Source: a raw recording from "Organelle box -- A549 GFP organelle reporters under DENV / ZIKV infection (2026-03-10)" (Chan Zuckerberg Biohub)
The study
Live A549 human lung adenocarcinoma cells, each well carrying one GFP-tagged marker (NPM1, H2BC21, ACTB, SLC3A2 or G3BP1), were imaged in 3D every 6 h on a spinning-disk confocal, in two uninfected wells and in wells given Dengue or Zika virus. The collection allows a marker to be compared across these conditions. Nobody chose this recording for what it shows; it may be uneventful.

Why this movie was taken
It is one of 29 uninfected control fields with this marker (wells A5, B5; this one is B5). Left panel: GFP-tagged G3BP1, a marker for stress granules, as the archive's maximum projection, which may not span the cells' whole depth; gamma 0.7, brightest parts can saturate. Right panel: the same field in label-free phase, reconstructed from brightfield, one plane. Only 4 frames, at 0, 6, 12 and 18 h after the first; cells can move, divide or detach unseen between them. 0.353 µm per pixel. No virus was added here. Contrast is fixed across the movies of this marker; bleaching, drift and focus are uncorrected. Fields of one well may overlap and are not independent replicates.

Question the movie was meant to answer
In uninfected cells, how is the G3BP1 signal distributed, and do it, the cells' shape or their number change over 18 h?

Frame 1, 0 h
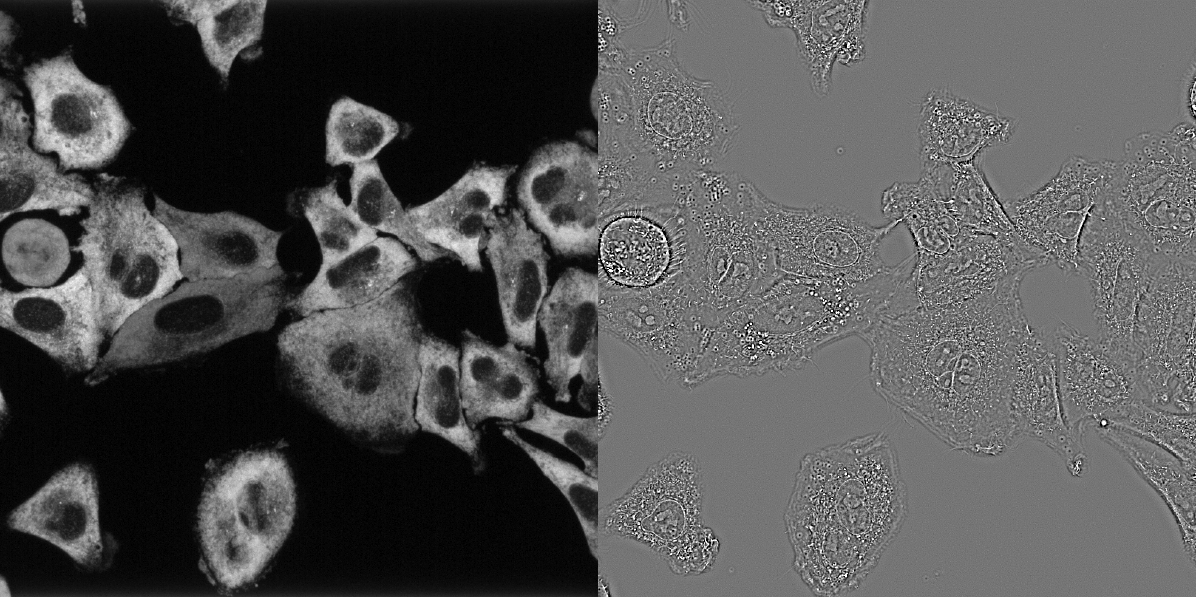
These A549 lung carcinoma cells are keeping G3BP1 in its unstressed, mostly dispersed state. G3BP1 is a cytosolic RNA-binding protein. In other work, when stress blocks translation initiation and ribosomes run off their mRNAs, the released RNA and G3BP1 condense together into stress granules (PMC10824102). Dengue and Zika viruses are reported to interfere with this response (PMC6613768), so these virus-free cells set the baseline for how often granules arise from culture and imaging alone.

Here G3BP1-GFP fills the cytoplasm as a fine-grained haze and is largely excluded from the oval nuclei. No cell has bright granules scattered through it, but at least eight carry one speck or a tight cluster of specks, about 1 µm across, close beside the nucleus. These could be small condensates, signal near the centrosome or Golgi, or autofluorescent lysosomes. Fainter specks over some nuclei could be cytoplasm above or below them, folded into the projection. Neighbouring cells differ in level: two adjoining spread cells are dimmer, perhaps because they express less or are thinner.

The cells form a loose, subconfluent epithelial patch with open substrate around it, and several have paired or lobed nuclei. One cell has rounded up, and G3BP1 extends throughout it with no nuclear outline except small darker central patches, probably chromosomes. Fine fibres fringing it in phase look like retraction fibres, so it is most likely in mitosis, its nuclear envelope broken down.

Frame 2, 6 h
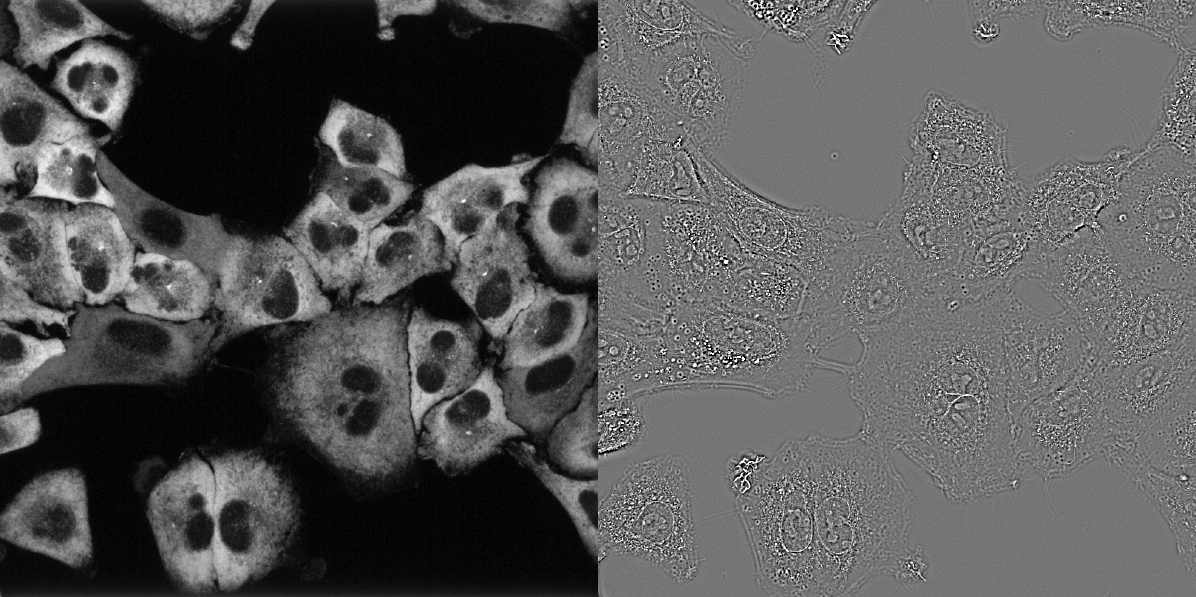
The patch is rearranging and spreading, probably with some division, while G3BP1 stays mostly dispersed in the cytoplasm. The isolated cell below it, which held two nuclei at 0 h with no visible boundary, is now two spread cells with a thin cleft running between their nuclei. Their combined G3BP1-GFP is only about a quarter higher than before, which argues against a second full-sized cell arriving. Either the binucleate cell divided, or two overlapping sisters drew apart. One carries a small extra nucleus, which suggests uneven chromosome segregation. The rounded cell is gone. Smaller cells with clustered, lobed nuclei now lie nearby and could be its daughters, but its fate cannot be traced. Other cells have moved in between the two dim cells, which remain dim, favouring lower expression. A third dim cell, with a lobed nucleus, now lies across the upper gap among the brighter cells.

The compact G3BP1-GFP specks beside or between nuclear lobes persist. The clearest are somewhat brighter than at 0 h, but for the area covered by cells they are scarcely more frequent, so they look like a standing feature of these cells; a small focus shift could change their brightness. In other work, a strong stress response scatters many granules through the cytoplasm and depletes the diffuse pool, which is not evident here.

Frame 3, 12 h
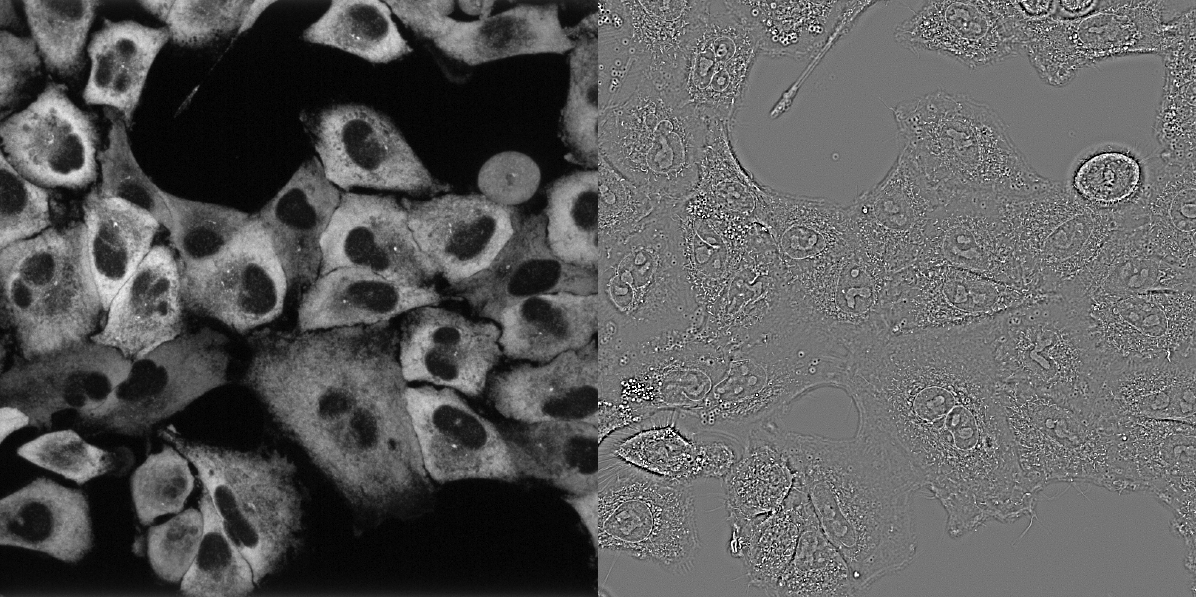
The patch is growing by division, spreading and probably arrivals, while G3BP1 stays dispersed. Where each dim cell lay at 6 h there are now two similarly dim, adjoining cells meeting at a thin seam, so each most likely divided and passed its low G3BP1-GFP level to both daughters. The lower pair has lobed nuclei pressed close to the seam; the upper pair has smaller nuclei than the cell it replaced. A third dim cell beside the upper pair probably corresponds to the one seen across the gap at 6 h, so it need not be a daughter. This favours heritable low expression over thinness. A newly rounded cell at the edge of the upper gap has even G3BP1 without a nuclear hole, and phase shows a compact central body, probably condensed chromosomes in mitosis. Two more rounded cells sit side by side at the border of the field and could be a pair finishing division.

The two spread cells below still adjoin each other, and two compact cells of similar size, with only faint nuclear outlines, now lie against them. The compact cells look like recent sisters, but their parent cannot be traced. Neighbours spread into the space between, leaving a small pocket of bare substrate.

Sparse specks persist beside nuclei, including next to the nuclear notch of one traceable cell. This favours a lasting perinuclear compartment over a transient stress response, although stable condensates or autofluorescent lysosomes remain possible. The diffuse pool shows no obvious loss into granules.

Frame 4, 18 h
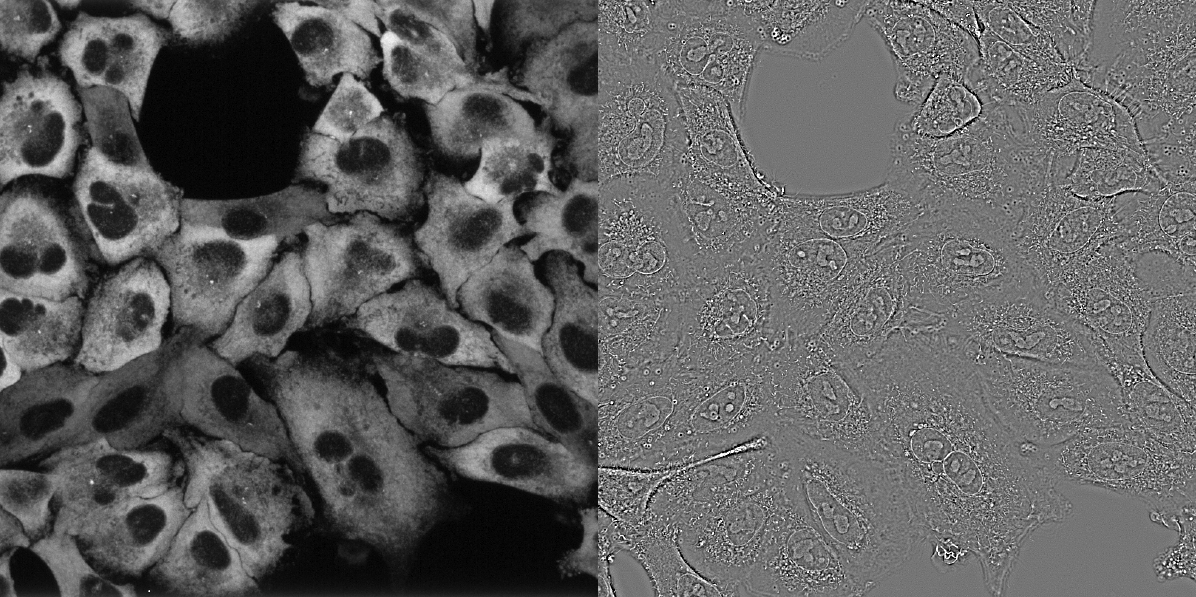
These uninfected cells are closing their open spaces while keeping G3BP1 dispersed. The wide upper gap is now a smaller, rounder hole, and the little pocket of bare substrate below is covered. Migration, spreading and division probably all contribute, including entry from outside the field. The two dim cells bordering the hole are now separated by a brighter cell that has pushed in between them, so probable sisters can be parted within hours. Their free edges are smooth and curve inward, perhaps held taut by contractile actin. The lower dim pair still adjoins, and a third dim cell of untraced origin now lies beside it. In the lower cluster, compact cells have flattened and now show clear nuclei, as expected after mitosis or reattachment.

The rounded cell is gone. Small, bright cells near its former place could be daughters, but 6 h is too long to trace them. The large cell below centre keeps two main nuclei in one shared cytoplasm, so there is no sign that it has divided. Its diffuse G3BP1-GFP is about one-sixth lower than at 0 h; bleaching, spreading or focus could explain this, since no scattered granules appear in it to take up the lost signal.

Perinuclear G3BP1-GFP specks remain few, no more frequent for the covered area than at 0 h. Over 18 h, growth and crowding therefore bring no visible widespread stress-granule response, though brief episodes between frames could be missed.

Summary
G3BP1 is an RNA-binding protein that stays soluble in the cytosol while translation runs normally. In other work, it condenses into stress granules when mRNA is released from polysomes (PMC10824102). In these virus-free A549 cells it stays dispersed and largely outside the nuclei from 0 to 18 h, apart from a few perinuclear specks, while the culture grows into its free space.

At 0 h the cells form a loose patch with one rounded, probably mitotic cell. By 6 h a neighbouring isolated cell with two nuclei has become two cells, by division or by the parting of overlapping sisters. By 12 h another cell has rounded, and dim cells appear to have formed dim pairs. The lower pair, still adjoining at 18 h, is the more convincing; the upper is harder to trace, because a third dim cell lies beside it and a brighter cell later separates its members. By 18 h the sheet is crowded and the wide upper gap is a small hole with smooth, arched edges, perhaps under contractile tension. Division, spreading and immigration probably all contribute.

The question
The movie answers this largely, within its four time points. All frames show diffuse cytoplasmic G3BP1-GFP, with level differences between cells but no scattered granules. Sparse perinuclear specks are present from 0 h and do not become more frequent: about 15, 20, 15 and 12 per 10,000 µm² of cell area. In one Zika and one Dengue field of the same collection, at the same contrast, such counts reach about 105 and 57 by 18 h and some cells fill with bright granules, so a response of that kind would have been visible here. The diffuse signal falls by about 15%, also within one traceable large cell; two other uninfected fields dim by a similar amount, so bleaching, spreading or thinning is likelier than condensation. Rounded cells at 0 and 12 h have G3BP1 throughout, without a clear nuclear hole. Cells change from a loose patch to a packed, more polygonal or elongated sheet, and their cover rises from a little under half of the field to roughly four-fifths. About 28 cells, counting partial ones, become about 45 by 18 h, though migration across the field edge contributes. Six-hour gaps hide brief granules.

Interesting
1. One or a few compact G3BP1-GFP specks, about 1 µm across, sit beside nuclei or in nuclear notches. They could mark a centrosomal or Golgi-adjacent pool, small condensates or autofluorescent lysosomes. Their presence at every time point is fairly certain, their identity is not. Untagged controls, co-staining for pericentrin, LAMP1 and a second granule protein, and cycloheximide, which inhibits classical stress granules (PMC10824102), would separate these.

2. Many cells have lobed or multiple nuclei, and the large central cell keeps two main nuclei plus smaller bodies without visibly dividing. This could reflect failed cytokinesis or chromosome missegregation. I am confident of the nuclear shapes, less of the cause. A DNA and lamin label filmed every few minutes would show their origin.

3. Low G3BP1-GFP seems to pass through division in the lower dim lineage. It could reflect heritable expression or partial silencing of the tagged gene; moderately sure. Tracking lineages, then sorting and regrowing dim cells, would test its stability, and arsenite would test whether it alters granule formation.

